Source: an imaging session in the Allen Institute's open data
# Inhibitory cells in visual cortex keep two stripe patterns apart beneath surges tied to movement

Turn a motionless striped pattern through half a circle and its orientation is the same as before. At most, the light and dark bars have changed places. In this mouse, more than half of the inhibitory neurons recorded in primary visual cortex told two such horizontal patterns apart. They did so for as long as half a minute without fading, although the task gave no reason to. Not one cell did the same reliably for the two vertical patterns.

That steady, selective signal lay beneath others that most of the cells shared. They burst when the picture changed, surged about as strongly when the mouse licked for water that was not there, and rose further when it walked. The session shows one inhibitory population carrying both a lasting signal of which pattern is on the screen and a running report of what the body is doing.

## The circuit and the experiment

Cortical inhibitory neurons release GABA onto their neighbours. Parvalbumin cells mainly restrain the cell bodies of excitatory neurons, somatostatin cells restrain their dendrites, and VIP cells mainly inhibit other inhibitory cells. Layer 1, just under the surface, has its own inhibitory types, which sit among fibres arriving from distant parts of the brain. The usual view is that many inhibitory cells pool input from differently tuned neighbours and so are broadly tuned themselves.

Here all these classes carried the calcium indicator jGCaMP8s and could not be told apart. A two-photon microscope imaged eight planes, each 400 µm wide, about 11 times a second for an hour. After removal of likely duplicates between planes, 500 cell bodies remained: 103 in layer 1 (36–76 µm deep), 190 in upper layer 2/3 (120–192 µm) and 207 deeper (240–302 µm). Activity is given as percentage change in fluorescence (ΔF/F), and differences as percentage points.

The mouse, a male of 15 weeks, stood head-fixed on a running disc. It was in the first operant stage of a change-detection task, which uses static, full-screen gratings (Garrett and colleagues, 2020, PMC7043888). A grating stayed on for a median of 12 s, and at most 85 s, before switching orientation. A lick within a second of the switch earned water, and an early lick postponed the switch. There were 194 changes among four gratings, at 0°, 90°, 180° and 270°. Twelve came with free water and are not scored as hits or misses.

Two things about these gratings are assumed. Following the usual convention, I call 0° and 180° vertical, and 90° and 270° horizontal. I also take the two versions of each orientation to differ in where their bars fall. The displayed images were not available to check.

The mouse was impatient, and early licks aborted 906 of 1,122 trials. It caught only 12 of 36 changes in the first 15 minutes, but then it was clearly using the screen. Between minutes 15 and 49 it caught 82 of 91 changes (90%), typically in 0.5 s. Its habitual licking alone would have caught about 46%.

## 1. Half the cells distinguish two gratings of the same orientation

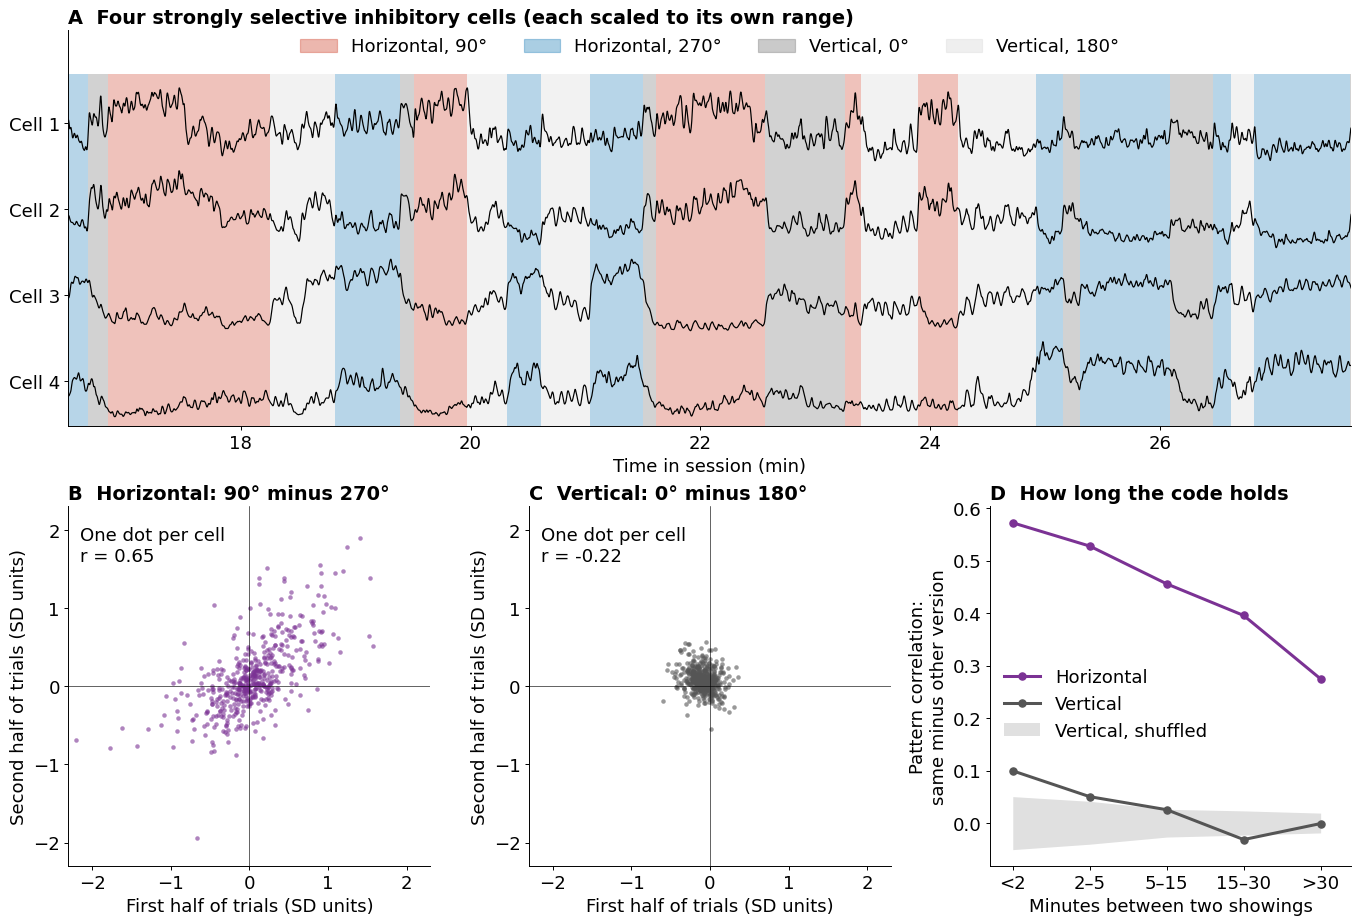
Some cells stayed high through one horizontal grating and low through the other, while other cells did the reverse (panel A). From two seconds after a change onward, 271 of the 500 cells (54%) differed between the two versions, with running, reward and time in the session allowed for. Shuffling the gratings' labels typically left no such cell, and never more than 43. The median difference in the selective cells was 13 points. Of these cells, 162 preferred the 90° version and 109 the 270° version, so the population average barely told the two apart. The pattern across cells did: one second of activity identified the version on all 97 held-out showings.

Selective cells made up 46% of layer 1, 52% of the middle planes and 60% of the deep planes. Their preferences agreed between the first and second halves of the trials (r = 0.65, panel B). The signal belonged to the cell bodies, where it was about five times larger than in the surrounding mesh of fibres, the neuropil. Opposite preferences were intermingled, and near neighbours were only slightly alike (r = 0.06).

Orientation itself affected a similar number of cells, 237, of which 187 favoured horizontal. In 65% of all cells, the two horizontal versions differed from each other more than their average differed from vertical.

The probable mechanism is ordinary receptive-field structure. A cell whose inputs favour light at one place and dark at another will be driven by one placement of the bars and not by its opposite. Whatever pooling these inhibitory cells perform, it does not average that away. The bars in this protocol are coarse, about 12° wide, so some cells may simply be reporting whether their patch of the world is light or dark.

## 2. The vertical gratings leave no lasting signature

For the vertical pair, the same comparison found no selective cell. Preferences did not repeat between the two halves of the trials (r = −0.22, panel C), and the population identified the version on 51 of 97 showings, which is chance. The cells still separated vertical from horizontal on 192 of 194 showings.

A faint, short-lived distinction did exist (panel D). When two vertical showings fell within two minutes of each other, their activity patterns were more alike if they were the same version, by 0.10 in correlation (p < 0.001 against shuffles). That advantage halved at separations of two to five minutes and was gone beyond fifteen. For horizontal gratings it began at 0.57 and was still 0.28 after more than half an hour.

My best guess is that the eye explains this. Head-fixed mice make mostly horizontal eye movements, averaging 10–20° (Meyer and colleagues, 2020, PMC7284311). A sideways shift of that size slides horizontal bars along themselves and changes little on the retina. The same shift can swap light for dark in a vertical grating. A code fixed to the retina would then look stable for one orientation and scrambled for the other.

The evidence is incomplete, because no eye positions were available. One prediction also failed: within a single long showing, the pattern was not clearly less stable for vertical than for horizontal gratings (correlations of 0.51 and 0.57 across eight seconds, p = 0.3). The two vertical images may simply have been more alike on the screen.

## 3. Half a minute of the same picture does not weaken the signal

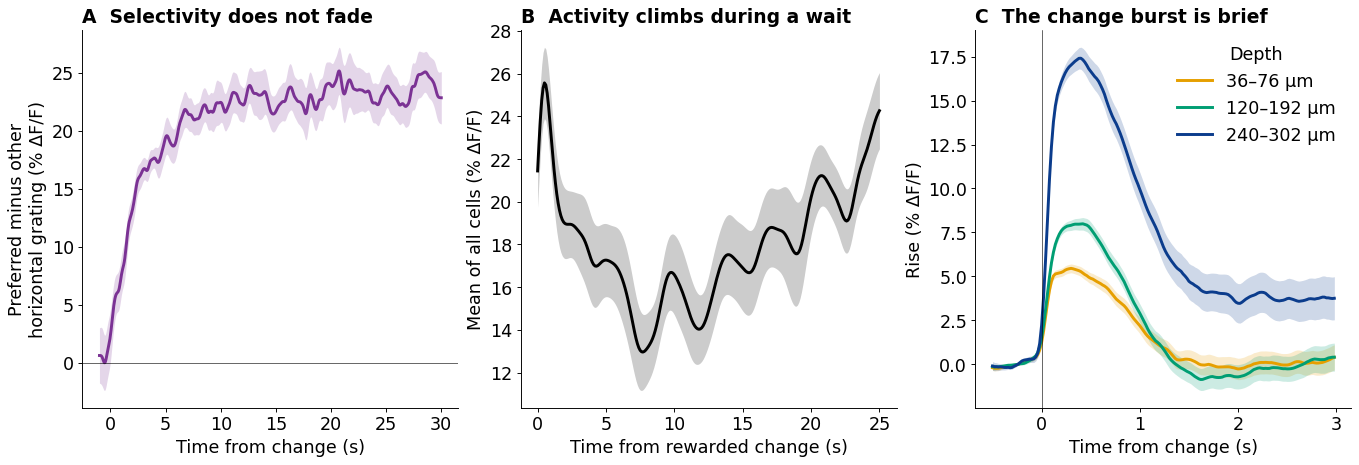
Visual responses usually adapt to an unchanging image. The difference between the two horizontal gratings did not (panel A; shading shows standard errors). In the 15 horizontal showings that lasted over 30 s, the gap between preferred and other version was 20 points at 5–7 s, 22 points at 10 s and 24 points at 25–30 s. These values come from cells chosen on other trials. Some single cells did drop abruptly partway through a long showing, but the population held.

The gap took about 1.5 s to reach half its final size, and it halved within 0.65 s of the grating being replaced. The slow rise may be calcium accumulating, because firing inferred from the fluorescence showed the full difference within the first half second. The persistence is the secure result. It could reflect sustained input from the thalamus, or small eye and body movements that keep refreshing the image.

Overall activity did not run down either. After a reward it sank for about eight seconds and then climbed (panel B). In 19 long waits without running, it rose from 15% at 5–10 s to 21% at 20–25 s, increasing in 15 of them (p < 0.001). That brought it back to about its level before the change. Over the same interval licking fell from 1.6 to 0.9 licks a second and disc movement hardly changed. Allowing for those movements still left a rise of about 4 points. The climb may be arousal recovering after a drink, or growing impatience for the next one, since these were waits that the mouse prolonged by its own early licks.

## 4. A change sets off a brief, shared burst that grows with depth

Each switch of the grating added a very different signal (panel C). Compared with lick-free moments when nothing changed, 399 cells (80%) were excited within 0.4 s. The average rise was 10.5 points, against 0.2 on sham trials in which the grating stayed put. Most of the excited cells, 340, responded to changes in both directions. Another 27 cells (5%) appeared suppressed, but this may come from subtracting the brightening neuropil, because almost none dimmed in raw fluorescence.

The burst reached half height within about one imaging frame, a tenth of a second, peaked near 0.4 s and had fallen by half at 1 s. The mouse's licking response prolonged it. When no lick followed, it measured 9 points, peaked at 0.25 s and had halved by 0.75 s. Over all changes it averaged 5 points in layer 1, 7 in the middle planes and 16 in the deep planes. The share of excited cells rose likewise, from 64% to 78% to 89%. No delay between depths could be resolved.

Deep cells did not simply give bigger signals, because running raised all three depths almost equally, by 26–29 points. Nor is the gradient unique to vision, since the surge that came with licking was nearly twice as large in the deep planes as in layer 1. The steeper, threefold gradient of the burst may follow the feedforward path. Visual input enters layer 4 and spreads upward, and parvalbumin cells, which follow local excitation closely, are common at the deeper levels and essentially absent from layer 1. A sudden new image would recruit fresh excitatory cells, and these would pull inhibition up with them.

The burst did not habituate while the mouse worked. With the animal stationary, it measured 10.5, 11.7 and 11.5 points in three successive stretches covering the first 49 minutes.

## 5. A fruitless bout of licking recruits the cells about as strongly as a new picture

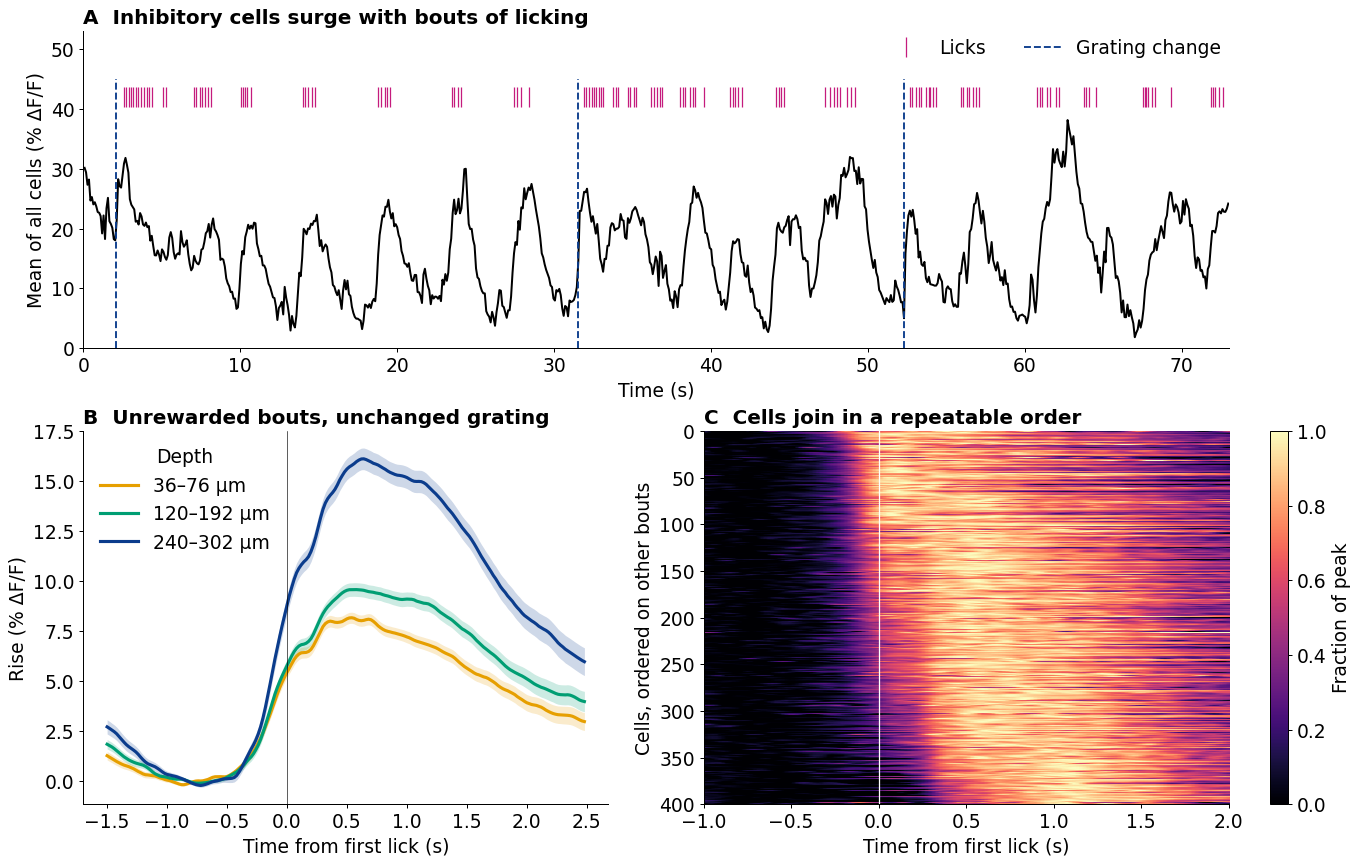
While it waited, the mouse tried the spout about every three seconds, typically with three licks. The inhibitory population rose and fell with this self-made rhythm (panel A). Across 326 isolated bouts with no reward, no running and no change on the screen, 480 cells (96%) became more active and 9 less. The surge averaged 11 points, as much as the response to a real change, though it built more slowly. In layer 1 it was the larger of the two, at 8 points against 5.

The surge began about 0.3 s before the tongue touched the spout and was more than half grown at contact (panel B). Touch and taste therefore cannot have started it. Cells joined in a repeatable order (panel C). Among the 400 clearest responders, the earliest tenth reached half height at least 0.16 s before contact and the latest tenth at least 0.28 s after. The order agreed between separate sets of bouts (rank correlation 0.89) and had little to do with depth. Differences in calcium handling could account for part of it.

Brain motion is an unlikely cause, because it should brighten some cells and dim others, whereas nearly all brightened. The disc twitched by about 1 cm/s as the surge began, so a bout involved more of the body than the tongue, but the surge was about the same size in the bouts with least and most disc movement. It did not seem to need a grating: the three isolated bouts before the first grating appeared gave surges of 7–12 points, though three is a small sample.

Cells with large lick surges tended to have large bursts at changes that drew no lick (rank correlation 0.34), so the two events draw on overlapping cells. The likely source of the surge is a signal accompanying the start of movement, carried by motor-related inputs or by neuromodulators. Cholinergic and noradrenergic fibres in cortex are known to track rapid changes in arousal (Reimer and colleagues, 2016, PMC5105162). Eye movements made with each bout might add a visual part, although the surge was not reliably larger under vertical stripes, where sideways shifts should matter most.

## 6. Walking lifts the population to a high level

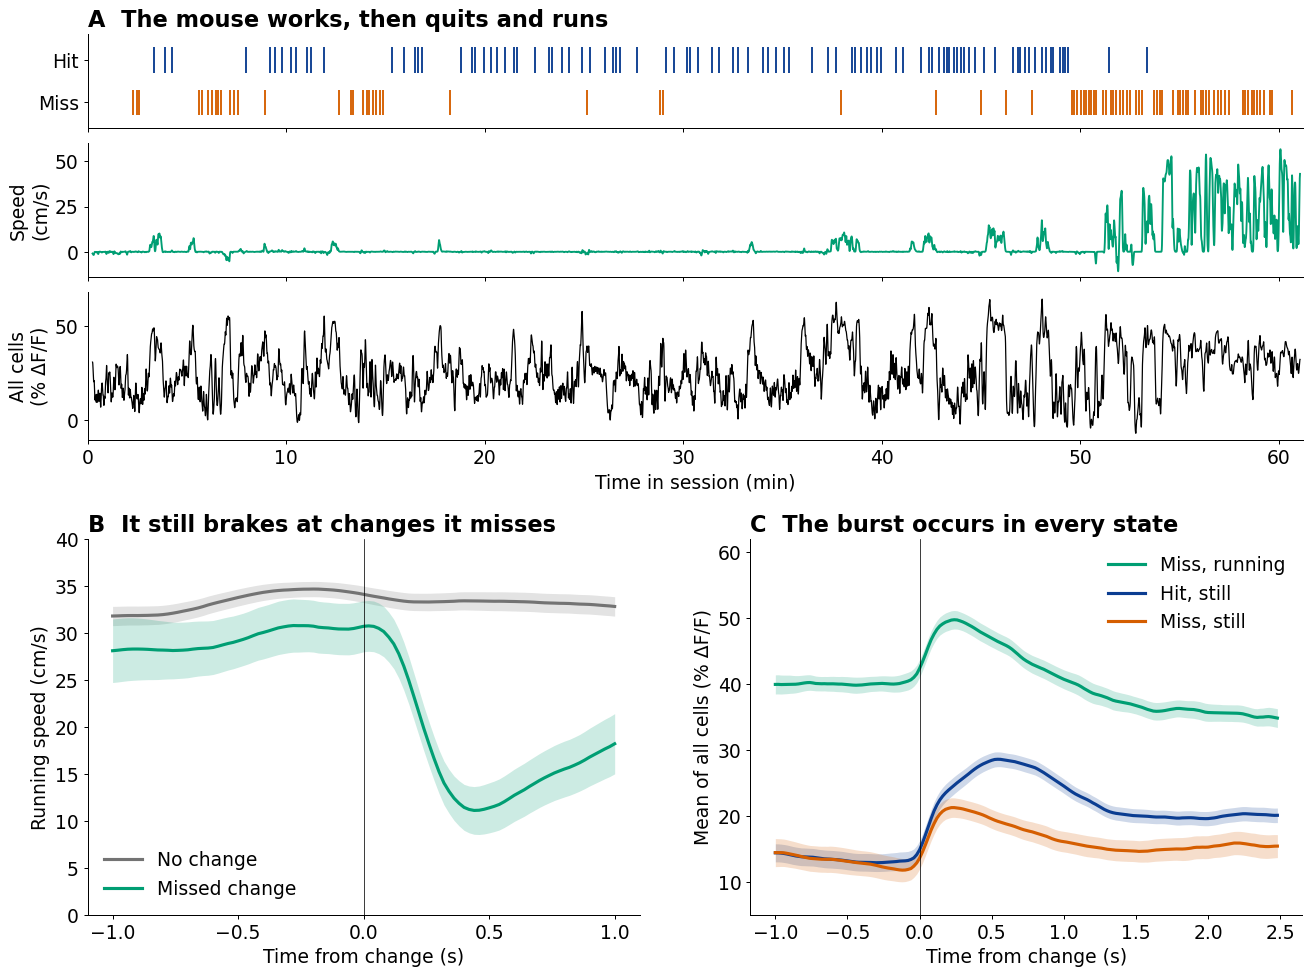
Locomotion was the strongest influence of all (panel A). In the last eleven minutes, when the mouse alternated between standing and running, average activity was 11% at rest and 39% on the move. Over the session, 396 cells followed locomotion more closely than chance and only 3 opposed it. Speed mattered much less than moving at all. In those last minutes, going from a shuffle of 2–5 cm/s to more than 40 cm/s added only about 5 points, with 29% of cells more active in fast than in slow running and 6% less active. Activity also remained high, at 35%, when the mouse ran in the few seconds after the last grating.

For the average cell, movement and licking together predicted 28% of the variation in held-out activity, while the gratings and their changes predicted about 6%. Yet the grating signal survived the change of state. The pattern that separated the horizontal gratings while the mouse stood and worked still identified 29 of 30 showings in the final period, much of it spent running.

A well-known model has locomotion excite VIP cells, which then silence somatostatin cells. That predicts a sizeable suppressed group, and almost none appeared. The result instead agrees with reports that running raises the activity of VIP, somatostatin and parvalbumin cells alike during visual stimulation (Pakan and colleagues, 2016, PMC5030095). That most of the rise comes with the slowest walking suggests a change of brain state, although saturation of the indicator could contribute. Cells that gained most from running tended to have smaller change bursts (rank correlation −0.23), a hint that different classes weight the two inputs differently.

## 7. The circuit keeps reporting changes after the mouse stops answering

At about 49 minutes, having received roughly a millilitre of water, the mouse abruptly quit. It caught only 2 of the last 55 changes and took to running. It had not stopped seeing them. On 23 late misses that found it running, it slowed on 22, from an average of 30 to 12 cm/s (panel B). Half of that braking was complete in about a quarter of a second, sooner than its usual lick. Speed fell by more than half after 61% of these changes, against 9% of comparable moments without one.

The inhibitory cells reported these same changes with a burst of 9.5 points, added on top of their high running level (panel C). Across the whole session, population activity rose on 82 of the 86 misses. These misses therefore look like failures to act on a change that had reached the cortex. Whether the braking depends on cortex or on a subcortical route is unknown.

The burst was not wholly independent of behaviour. With the mouse stationary, hits and misses began from the same baseline, 12–13%, but the burst was 12 points on hits and 8 on misses. It was smallest, at 7.5 points, after the mouse quit. About 3 points of the hit advantage remained after allowing for baseline and time in the session. While the mouse was still working, hits and misses rose identically for the first 0.2 s and parted only as the lick approached. Because the lick surge begins before the lick, the advantage could be preparation to move as easily as better seeing.

## What the session suggests

In this one animal, early in training, the summed activity of inhibitory cells was a poor guide to what was on the screen. A new grating and a fruitless lick raised it about equally, and walking raised it more than either. The grating's identity was carried by the differences between cells, which separated even the two horizontal patterns, did not fade over half a minute and largely survived changes of state.

If these calcium signals reflect GABA release, excitatory neurons here receive two kinds of inhibition at once: a broad kind that follows events and movements, and a patterned kind that persists as long as the image does. Excitatory cells were not recorded, so that consequence is a conjecture. Nor can one session say whether training created any of this, or which inhibitory classes carry each part.

